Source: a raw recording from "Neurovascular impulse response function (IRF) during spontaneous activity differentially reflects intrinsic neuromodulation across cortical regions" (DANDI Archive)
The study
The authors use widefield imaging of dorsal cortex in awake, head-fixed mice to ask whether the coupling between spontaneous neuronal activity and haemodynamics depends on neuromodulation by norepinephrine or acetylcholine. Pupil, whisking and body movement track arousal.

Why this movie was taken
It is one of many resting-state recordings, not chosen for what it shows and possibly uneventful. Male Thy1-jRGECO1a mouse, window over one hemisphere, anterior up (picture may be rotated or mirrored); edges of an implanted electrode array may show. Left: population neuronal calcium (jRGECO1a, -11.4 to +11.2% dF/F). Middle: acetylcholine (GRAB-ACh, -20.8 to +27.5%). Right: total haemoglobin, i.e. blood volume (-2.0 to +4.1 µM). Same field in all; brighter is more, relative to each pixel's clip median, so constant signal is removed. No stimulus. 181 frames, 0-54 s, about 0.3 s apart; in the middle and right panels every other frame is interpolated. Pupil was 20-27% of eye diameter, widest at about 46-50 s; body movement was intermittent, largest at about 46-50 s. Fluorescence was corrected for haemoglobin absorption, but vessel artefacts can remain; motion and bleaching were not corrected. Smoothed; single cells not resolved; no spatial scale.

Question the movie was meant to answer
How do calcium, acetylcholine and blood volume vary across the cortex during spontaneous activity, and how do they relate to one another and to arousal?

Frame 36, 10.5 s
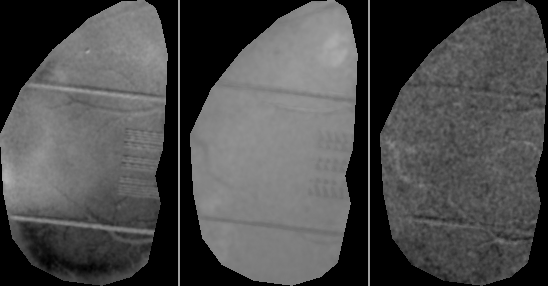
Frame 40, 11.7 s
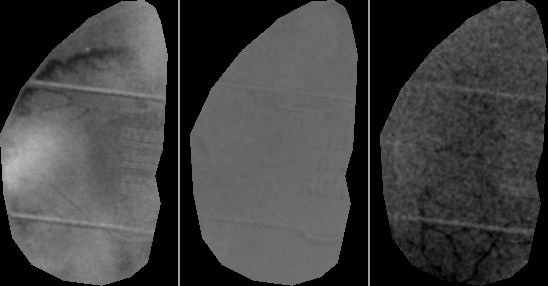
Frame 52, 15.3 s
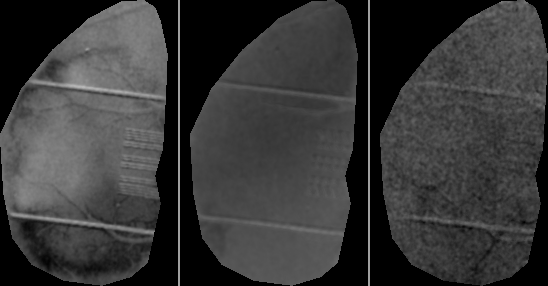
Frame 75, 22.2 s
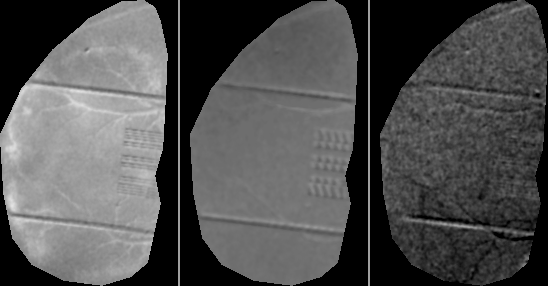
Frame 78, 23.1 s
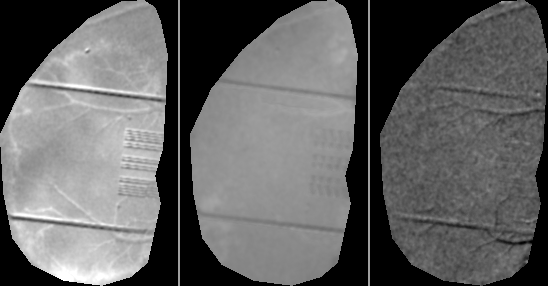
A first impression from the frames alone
A repeated rest motif: posterior calcium drop, then (in three of four cases) a lateral focus, then a frontal-lateral drop about 1.2-1.5 s later. Frames and notes: posterior calcium falls at 10.5, 15.3, 31.8 and 51.0-51.3 s. Frontal-lateral drops follow at 12.0, 16.5, 33.0 and 52.8 s. A lateral focus lies between them at 11.7, 32.4 and 51.6 s and is unclear in the 15-16 s case. The notes treat these as separate pauses. All four sequences fall while acetylcholine is falling or low. The 27.6 s posterior drop breaks the pattern: frontal-lateral cortex brightens instead, with acetylcholine near its median. Established: quiet wakefulness can show slow, travelling cortical up and down states. Inference: an ordered posterior-to-frontal sequence of silencing may be permitted only at falling or low cholinergic tone. Four chosen examples among many fluctuations could be chance.

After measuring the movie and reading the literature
Back-to-front calcium drops: real frames, unproven sequence
In one resting mouse, brief drops in brain-cell calcium signal at the back of the cortex were in three clear cases followed about a second later by drops at the front and side, but across all ten automatically detected drops this happened no more than timing-shuffled events gave, and it did not show up in the five other movies opened, whereas the front-side drops themselves gathered in periods of low acetylcholine.

The proposed sequence fails its main test. Of ten posterior calcium drops detected automatically in this clip, four are followed by a frontal-lateral drop 0.9-1.5 s later, against 26% for jittered times (p=0.23), and 0 of 5 other movies show an excess.

The drops themselves are seen. Posterior calcium falls by 7-9.5% near 11, 15.5 and 31.8 s, and frontal-lateral calcium falls by 8-11% at 12.0, 16.5 and 33.0 s. Field motion (correlation 0.03-0.06) and blood volume (0.13) do not explain them; vessel outlines follow surrounding tissue at about 1.2 times the size. The fourth case, at 51 s, is weak. The supposed exception at 27.6 s does have a modest frontal-lateral drop one frame later. Five other drops have no clear sequel. The lateral focus adds little: 28% of 32 foci precede a frontal-lateral fall, against 20% of low-acetylcholine frames.

Some results favour an order in this movie. Posterior leads by 0.9 s with r=0.32; the value is 0.30 and 0.34 in the two halves and 0.20 without the three clear events. Some region and filter choices give p below 0.01, but the wider window gives p=0.30. In 3 of 9 other fields, correlation at these lags also exceeds its null, though peaking at 0-0.6 s. The same-mouse test would miss a motif following only half or three quarters of drops.

A simpler pattern repeats: deep frontal-lateral frames are commoner at low acetylcholine in 5 of 5 acetylcholine movies (7 of 8 fields at p<0.05), weakest in the second recording of this mouse (p=0.09), and reversed in the one norepinephrine movie. While acetylcholine falls, 47% of moments already precede a large frontal-lateral fall; after posterior drops it is 4 of 5 (p=0.06, uncorrected), or p=0.14 by another slope definition. Gating by acetylcholine is untested: arousal, behaviour and calcium vary with it, and high acetylcholine level gave the stronger effect in three events.

Processing could matter. The clip is 54 s of 600 s, chosen examples came from it, and calcium uses every third 10 Hz frame without averaging, so faster waves fold down and single-frame order is fragile. Median subtraction does not change timing. Neuronal silencing is inferred.

The nearest opened paper reports slow-wave motifs including visual-to-motor propagation; cholinergic control of quiet-wakefulness fluctuations is reviewed. The source paper was not found. I put state-driven regional drops at 78%, a true lead at 14%, cholinergic gating at 3%.

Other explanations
1. True ordered posterior-to-FL lead in this session. For: r=0.32 at +0.9 s in both halves; some ROI choices p<0.01. Against: 4 of 10 hits, p=0.23; p=0.30 over the wider window; 0 of 5 other movies. About 14%.
2. Order permitted specifically by low or falling ACh. For: 4 of 5 falling-ACh events against 0 of 5 others. Against: 47% base rate in the same state; with the steepest 30% definition p=0.14; low-ACh level p=0.37, while high-ACh level shows more (3 events, p=0.02); steepest-falling test in the 9 other fields p 0.70-0.999. About 3%. A causal test (ACh manipulation) cannot be run.
3. Vascular, motion or processing artefact as main cause. For: vessel-shaped outlines; visible edge motion. Against: a check values, broad parenchymal drops switching in 0.3 s. About 3%; a gain effect exaggerating vessel outlines remains likely.
4. Sampling: calcium shows every third 10 Hz frame, not averaged, so activity above about 1.67 Hz folds down and can make single-frame order spurious. Raw 10 Hz data were not available, so untested; it can contribute to any of these. About 2% as sole cause.

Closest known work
Nearest: PMC5401891 (opened, passages): voltage imaging of mouse cortex; recurrent slow-wave motifs incl. visual-to-motor (posteroanterior), more frequent toward awakening. Same: repeated back-to-front motif, state dependence. Different: depolarising waves, anaesthesia to awakening, no ACh. Left as new if it held: an awake calcium-drop order with about 1 s lag during ACh fall; not established here.
PMC9722264 (opened, passages): widefield calcium, mostly anterior-to-posterior slow waves, about 128 ms mean delay S1-V1, anaesthesia/sedation, no ACh.
PMC6331430 (opened, passages): review; slow fluctuations in quiet wakefulness, regional variation, cholinergic and thalamic control. Same: state dependence. Different: no sequence.
PMC7758730 (opened, passages): widefield low-frequency fluctuations reduced globally by engagement.
PMC11177117 (opened, passages): same indicators, calcium correlates with ACh.
PMC10238096 (not opened, abstract opening only): cholinergic axons track arousal.

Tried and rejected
Circular-shift null for event averages gave p=0.0 but ignores state clustering; replaced by local jitter and slope-matched draws. Lateral focus as a link: average before FL drops shows no consistent rise. Reverse FL-to-posterior test: no delayed effect in main. Motion and haemoglobin as causes rejected. First positive control for 790, with random lag, had power 0.07; repeated with fixed lag. ACh dependence of FL drops, missing for other movies in the first version, was run in a check.
NOT RUN: electrophysiology; 10 Hz full recordings; ACh manipulation; power in the other-mouse movies.

